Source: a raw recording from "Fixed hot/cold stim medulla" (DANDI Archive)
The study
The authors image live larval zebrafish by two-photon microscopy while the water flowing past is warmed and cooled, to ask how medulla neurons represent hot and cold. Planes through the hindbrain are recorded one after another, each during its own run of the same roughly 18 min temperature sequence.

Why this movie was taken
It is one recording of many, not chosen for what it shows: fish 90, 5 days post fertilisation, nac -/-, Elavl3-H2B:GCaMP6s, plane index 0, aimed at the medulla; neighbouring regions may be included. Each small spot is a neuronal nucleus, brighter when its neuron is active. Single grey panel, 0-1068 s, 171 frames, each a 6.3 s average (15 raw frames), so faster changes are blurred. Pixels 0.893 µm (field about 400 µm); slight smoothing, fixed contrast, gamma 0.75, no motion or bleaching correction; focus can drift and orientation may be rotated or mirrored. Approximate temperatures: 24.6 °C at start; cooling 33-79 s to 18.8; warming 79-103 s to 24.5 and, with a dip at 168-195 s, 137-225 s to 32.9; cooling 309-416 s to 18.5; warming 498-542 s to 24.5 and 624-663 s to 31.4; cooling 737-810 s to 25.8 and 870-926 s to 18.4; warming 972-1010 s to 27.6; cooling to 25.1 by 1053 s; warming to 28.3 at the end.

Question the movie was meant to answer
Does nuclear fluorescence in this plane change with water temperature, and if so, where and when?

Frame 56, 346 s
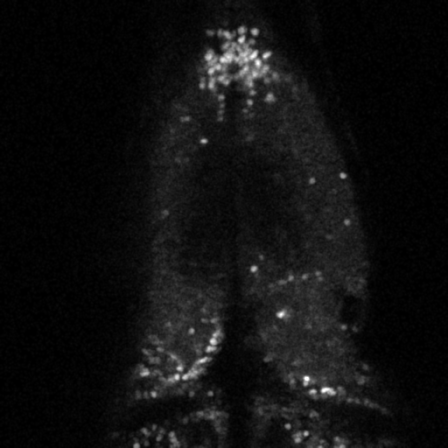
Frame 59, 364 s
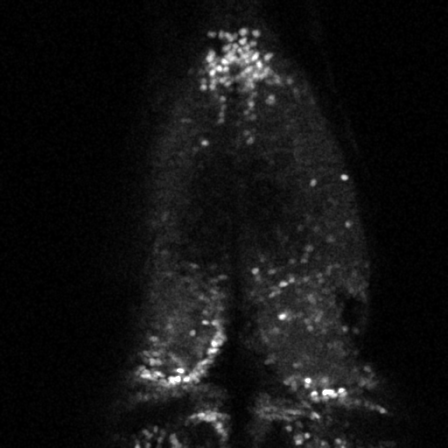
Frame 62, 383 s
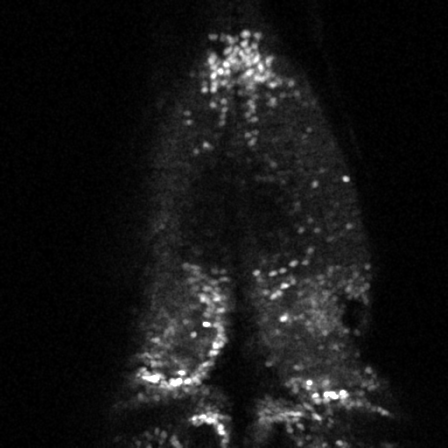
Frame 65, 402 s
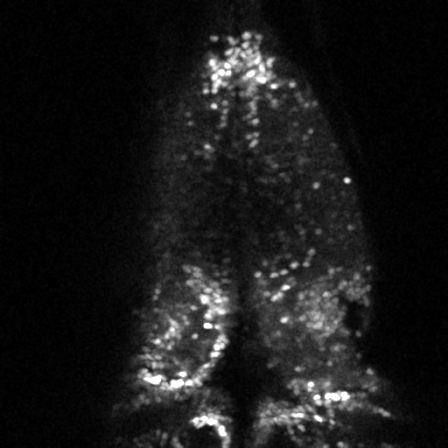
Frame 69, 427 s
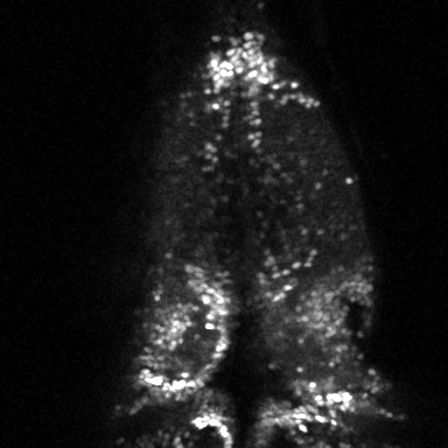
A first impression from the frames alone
Rostral neurons respond to a large fall from heat, not to an equally cold endpoint. In the first cooling (24.6 to 18.8 °C, 33-79 s) the arc, cleft and rims stay almost silent. In the uninterrupted fall from 32.9 to 18.5 °C they brighten in place from about 346 s, while the water is still near 28 °C. In the stepwise third fall (31.4 to 25.8, then 18.4 °C) the arc is partly recruited, but cleft neurons reach only about a fifth of their second-cooling level at the same final temperature. Absolute temperature cannot explain this, and ramp rates were similar in the first two coolings. Inference: these neurons may signal relief from heat or the size of an uninterrupted fall. Habituation by the third cycle, or a different focal plane, are the main rivals.

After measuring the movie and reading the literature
Rostral hindbrain neurons answer one cooling most strongly
In one larval zebrafish, all 36 measured nerve cells at a front edge and near the midline of the hindbrain brightened when warm water was cooled without a break from 32 to 18.5 °C, but as a group they answered far less to an earlier cooling from 25 °C or a later stepped cooling that ended equally cold; the cause is untested.

The test that would decide the cause, randomised cooling order with equal falls and rates, cannot be run on these recordings. All fish had one sequence, and no structural marker, z-stack or behaviour record was available. What follows is a measured difference with an inferred explanation.

Along an arc bordering the ventricle and a patch by the midline, all 36 measured nuclei (22 and 14) exceed dF/F 0.5 when water falls from 32 to 18.5 °C. In the first cooling, 24.6 to 18.8 °C, 12 of 36 do, 6 having done so beforehand; 31 of 36 do at the end of the stepped third cooling. The difference is therefore chiefly size: arc median 0.33, 9.2 and 2.2, midline patch 0.46, 5.4 and 0.9. Lateral cold cells respond in all three, so the indicator and the water worked.

Focus is the main worry. Two later recordings of this fish slide through anatomical levels. The main movie does not jump and faint nuclei are detectable at the arc in the first cooling, but small drift remains possible. Plane 3 returns near its first-cooling level late in the second cold period: the arc (21 nuclei) is 5.46 against 0.65, but its midline patch differs little and its most rostral rim already answers the first cooling.

Fish 94, with nuclei visible throughout, repeats the full pattern only in a cluster of seven (0.52, 7.1, 0.57, 1.0). Its right rim of twenty nuclei answers the first cooling and small temperature dips, then weakens: 0.7 near 26 °C in the third fall against 4.5 in the second. Other cells there prefer the third cooling, 55 against 63 selective for the second, so the effect is not general. Fish 85 does not show it clearly.

Total size of fall is not needed for the arc, which is on after 6 °C. Leaving heat is not sufficient, given the weak third fall. Cooling relative to an adapted temperature fits better than coldness or rate in most groups, but heat memory times coldness does as well or better in three. I lean to relative cooling with later weakening, at about 45%. The third fall was also slower after milder heat.

The nearest paper opened, in mouse cortex, already reports cooling coded as change from baseline (PMC9946826). No source paper was found. What remains new is the location and the weak later response. Six-second averaging cannot create minute-long differences; single-plane focus could alter their size.

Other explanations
1. Relief from heat, or heat memory times coldness. For: better than the plain drop model in arc (0.90 vs 0.85), rim (0.89 vs 0.82), and equal in fish 94 rostL (0.82 vs 0.81); main arc is weak when cooled from 25 °C. Against: worse in cleft (0.78 vs 0.81) and fish 94 rim (0.31 vs 0.44); that rim answers cooling from 24.6 °C in 14 of 20 nuclei (8 of 20 exceeded the same level beforehand). Heat before the third fall was shorter and milder. About 30%.
2. Size of an uninterrupted fall. For: the largest fall gives the largest response; cleft cells start late. Against: arc and fish 94 cells are strongly on after about 6 °C of the second fall. About 10%.
3. Rate. First step of the third fall was slower (about 0.08 against 0.13 °C/s), which may contribute there; the first cooling was as fast as the second. About 5% alone.
4. Focal shift. Planes 2 and 3 of this fish jump by anatomical levels. Against as the whole cause: plane 3 returns near its first-cooling plane at frames 80-85 (outline correlation 0.62-0.72), and fish 94 nuclei stay visible in all epochs. About 10% in the main movie, where small drift could exaggerate the first-cooling silence.
5. Arousal or movement. No tail record; fish 94 has a whole-field event near 854 s. Not excluded.

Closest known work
PMC9946826 (passages opened) is the nearest opened: in mouse cortex cooling is encoded by the size of the temperature change and warming by absolute temperature, consistent, it says, with afferent and spinal neurons. Same: cooling relative to the start. Differs: mouse cortex, 2 s steps. Left as new: the zebrafish rostral hindbrain location and the weak answer to a later fall from heat.
PMC10624821 (passages opened): Drosophila neurons track rate of change independent of absolute temperature. Differs: fast transients to both directions; rate alone fails here.
PMC10849091 (Palieri et al. 2024, zebrafish preoptic area and dorsal habenula): tried, not in the open collection, so unchecked. Known only from a citation in PMC13121368 (passages opened), which says the preoptic area contributes to navigation from deviations from optimal water temperature. Different region.

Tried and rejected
Measurements against the reading: fish 94 right rim answers the first cooling (median 1.24; 0.40 against 0.52 for the second when scaled to each maximum, n=13). In fish 94, 63 of 223 responsive nuclei are second-cooling selective, but 55 prefer the third to the second and 19 the first to the second. Fish 85: 25 of 263 selective, scattered; large rostral clusters respond in all coolings. Plane 3 cleft and most rostral rim respond in the first cooling. The first-cooling figures in main are little above the pre-stimulus level (arc 0.33 vs 0.22).
Plane 2, second versus third: ratio 0.47 rostrally (n=87), 0.83 elsewhere, with an imperfect baseline plane. Its first cooling and the plane 3 third/second ratios were discarded for focus changes.
Circularity: checks 'red' nuclei are selected on the effect; main polygon nuclei come from second-cooling images, which favours the second cooling; fish 94 nuclei come from a quiet epoch. Held-out selection was not done in main. Model fits are in-sample.
Averaging and projection: these are single planes, not projections; 6.3 s averages blur timing but cannot make minute-long differences between cycles. Averaging before motion correction, out-of-focus light, single-plane drift and the display ceiling (which would understate the second cooling) can alter sizes. Temperatures are caption line fits.

